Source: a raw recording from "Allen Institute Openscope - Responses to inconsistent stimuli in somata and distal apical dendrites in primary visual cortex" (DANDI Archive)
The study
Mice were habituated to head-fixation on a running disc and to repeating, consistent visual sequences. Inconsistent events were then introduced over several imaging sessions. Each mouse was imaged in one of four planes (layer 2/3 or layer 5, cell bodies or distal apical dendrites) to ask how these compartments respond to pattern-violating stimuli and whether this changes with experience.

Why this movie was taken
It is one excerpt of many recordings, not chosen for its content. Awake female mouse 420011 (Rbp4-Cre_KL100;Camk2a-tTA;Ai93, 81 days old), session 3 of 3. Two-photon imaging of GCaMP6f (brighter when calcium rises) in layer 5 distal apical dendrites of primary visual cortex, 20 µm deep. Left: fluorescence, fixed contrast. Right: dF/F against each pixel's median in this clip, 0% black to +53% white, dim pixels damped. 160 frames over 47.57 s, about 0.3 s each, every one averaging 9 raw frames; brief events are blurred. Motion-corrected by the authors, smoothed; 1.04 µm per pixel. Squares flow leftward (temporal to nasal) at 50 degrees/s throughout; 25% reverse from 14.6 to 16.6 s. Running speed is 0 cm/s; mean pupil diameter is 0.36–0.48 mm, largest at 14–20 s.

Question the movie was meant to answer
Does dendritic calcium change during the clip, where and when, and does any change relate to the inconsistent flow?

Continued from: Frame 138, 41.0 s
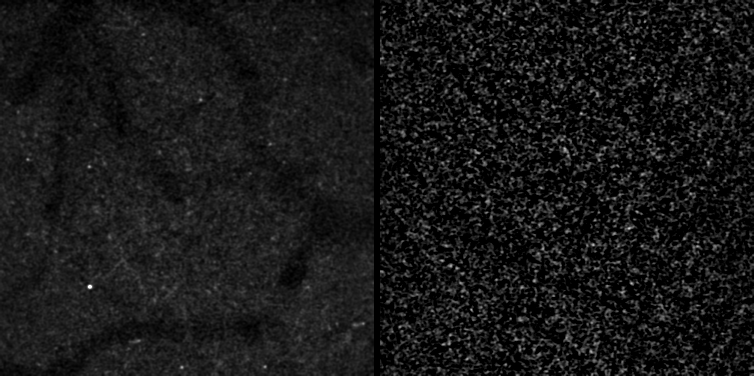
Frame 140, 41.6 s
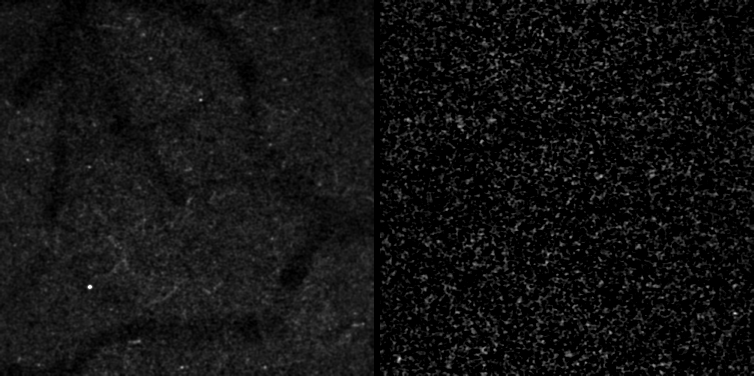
The tufts stay quiet while the dense dF/F background drops away. It remains nearly as dense at 41.3 s as at 41.0 s, then falls to sparse by 41.6 s. The indicator-free vessels brightened and dimmed with it, while neuropil signal relative to them stayed at or slightly below its usual level. A field-wide offset therefore came and went, and calcium clearing from many dendrites is not needed to explain the fall.

A thin forked process near the brightest spot and oblique segments above the lower vessel show in fluorescence with little matching dF/F. They are probably resting dendrites, easier to see once the added haze is gone, rather than active branches.

A few patches of dF/F rise between the left and central vessels at 41.6 s, too weak to separate from noise. A compact point near the lower left corner brightens with faint matching fluorescence, and may be a spine or crossing dendrite. No branch-length event follows, and flow remains consistent.

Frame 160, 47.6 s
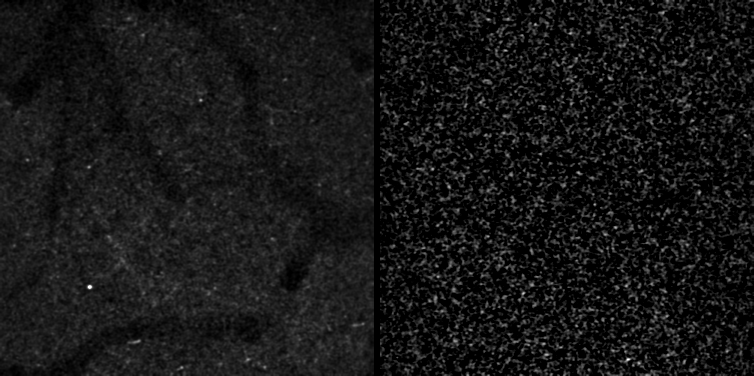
A layer 5 tuft branch produces the strongest branch-length calcium event of the clip, again under consistent flow. At 42.5 s an oblique dendrite just right of the upper right vessel is bright along tens of micrometres in both fluorescence and dF/F, with one spot in line across the vessel. Its course matches the branch that lit at 36.5 s, so the same dendrite was recruited again. Spots toward the top margin brighten with it, and these sites also rose with points on this branch at 9.3 s. They are therefore probably pieces of one cell's tuft, which favours a widespread tuft event or whole-cell spike over a spike confined to this branch.

The branch is faint at 42.8 s and dark by 43.1 s. The punctum between the central and upper right vessels that fired at 28.1 and 29.3–29.6 s then becomes active again, rising at 42.8 s, peaking at 43.1 s and flickering until about 45.2 s. It outlasts the branch and is probably a separate spine, crossing dendrite or bouton.

The diffuse dF/F is dense at 47.6 s without an active branch, and the vessels brighten with it. The clearest branch events therefore fell outside the reversal.

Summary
Layer 5 pyramidal neurons send apical tufts into layer 1, where, in other work, feedback inputs arrive and strong drive or backpropagating spikes open NMDA receptors and calcium channels. Here GCaMP6f showed mostly quiet tufts with sparse, brief signals in a stationary mouse, interrupted by one sustained episode. At 12.6 s, 2 s before the reversal, neuropil fluorescence stepped up by about 8% across the field and many puncta became active. It stayed raised through the reversal (14.6–16.6 s), peaked near 11% above its usual level at 15.9 s, and was over by about 19 s. Resting structures brightened far more often than they dimmed and vessels kept their outlines, which favours calcium over refocusing. An oblique dendrite at the right margin fired at 13.5 s, within this episode. Other synchronous or branch events came at 9.3, 22.4, 28.1, 36.5 and 42.5 s under consistent flow. A faster diffuse flicker also brightened the empty vessels, so it is mostly not dendritic calcium.

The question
Partly. Dendritic calcium probably changed both locally and across the field. The largest sustained change spans the inconsistent flow: about 45 of 250 resting structures were brighter during it and only 3 dimmer. But the rise began 2 s earlier, was already 7–9% by 13.5 s, and gained only a few percent more during the reversal. It overlapped the large pupil, and neuropil signal followed pupil size over the clip (correlation about 0.8). Two comparison recordings, one from this mouse, showed a similar relation without needing an inconsistent stimulus. Arousal is therefore the more likely main cause. All branch-length events fell under consistent flow. One trial cannot exclude a small violation response on top of the arousal-linked rise.

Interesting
The episode at 12.6–18 s probably reflects an arousal-linked drive to many tufts. Confidence is moderate: timing and pupil agree, but pupil was averaged over 2 s and a small depth change is not fully excluded. Many reversals sorted by pupil size, with a calcium-insensitive red fluorophore in the same dendrites, would separate arousal from violation.

The dendrite beside the upper right vessel lit at 36.5 and 42.5 s, and points on it rose with the same upper-neuropil sites at 9.3 and 42.5 s. These are probably pieces of one cell's tuft. I am fairly confident of the recurrence, less so of the mechanism. In other work, fewer than 3% of layer 5 tuft transients in this area were confined to one branch (PMC6974354), which favours a widespread event. Simultaneous soma and tuft imaging would test this.

One punctum between the central and upper right vessels fired at 28.1, 29.3–29.6 and 42.8–45.2 s, mostly without neighbours. It could be a spine, a crossing dendrite or a bouton; sparse labelling would tell.

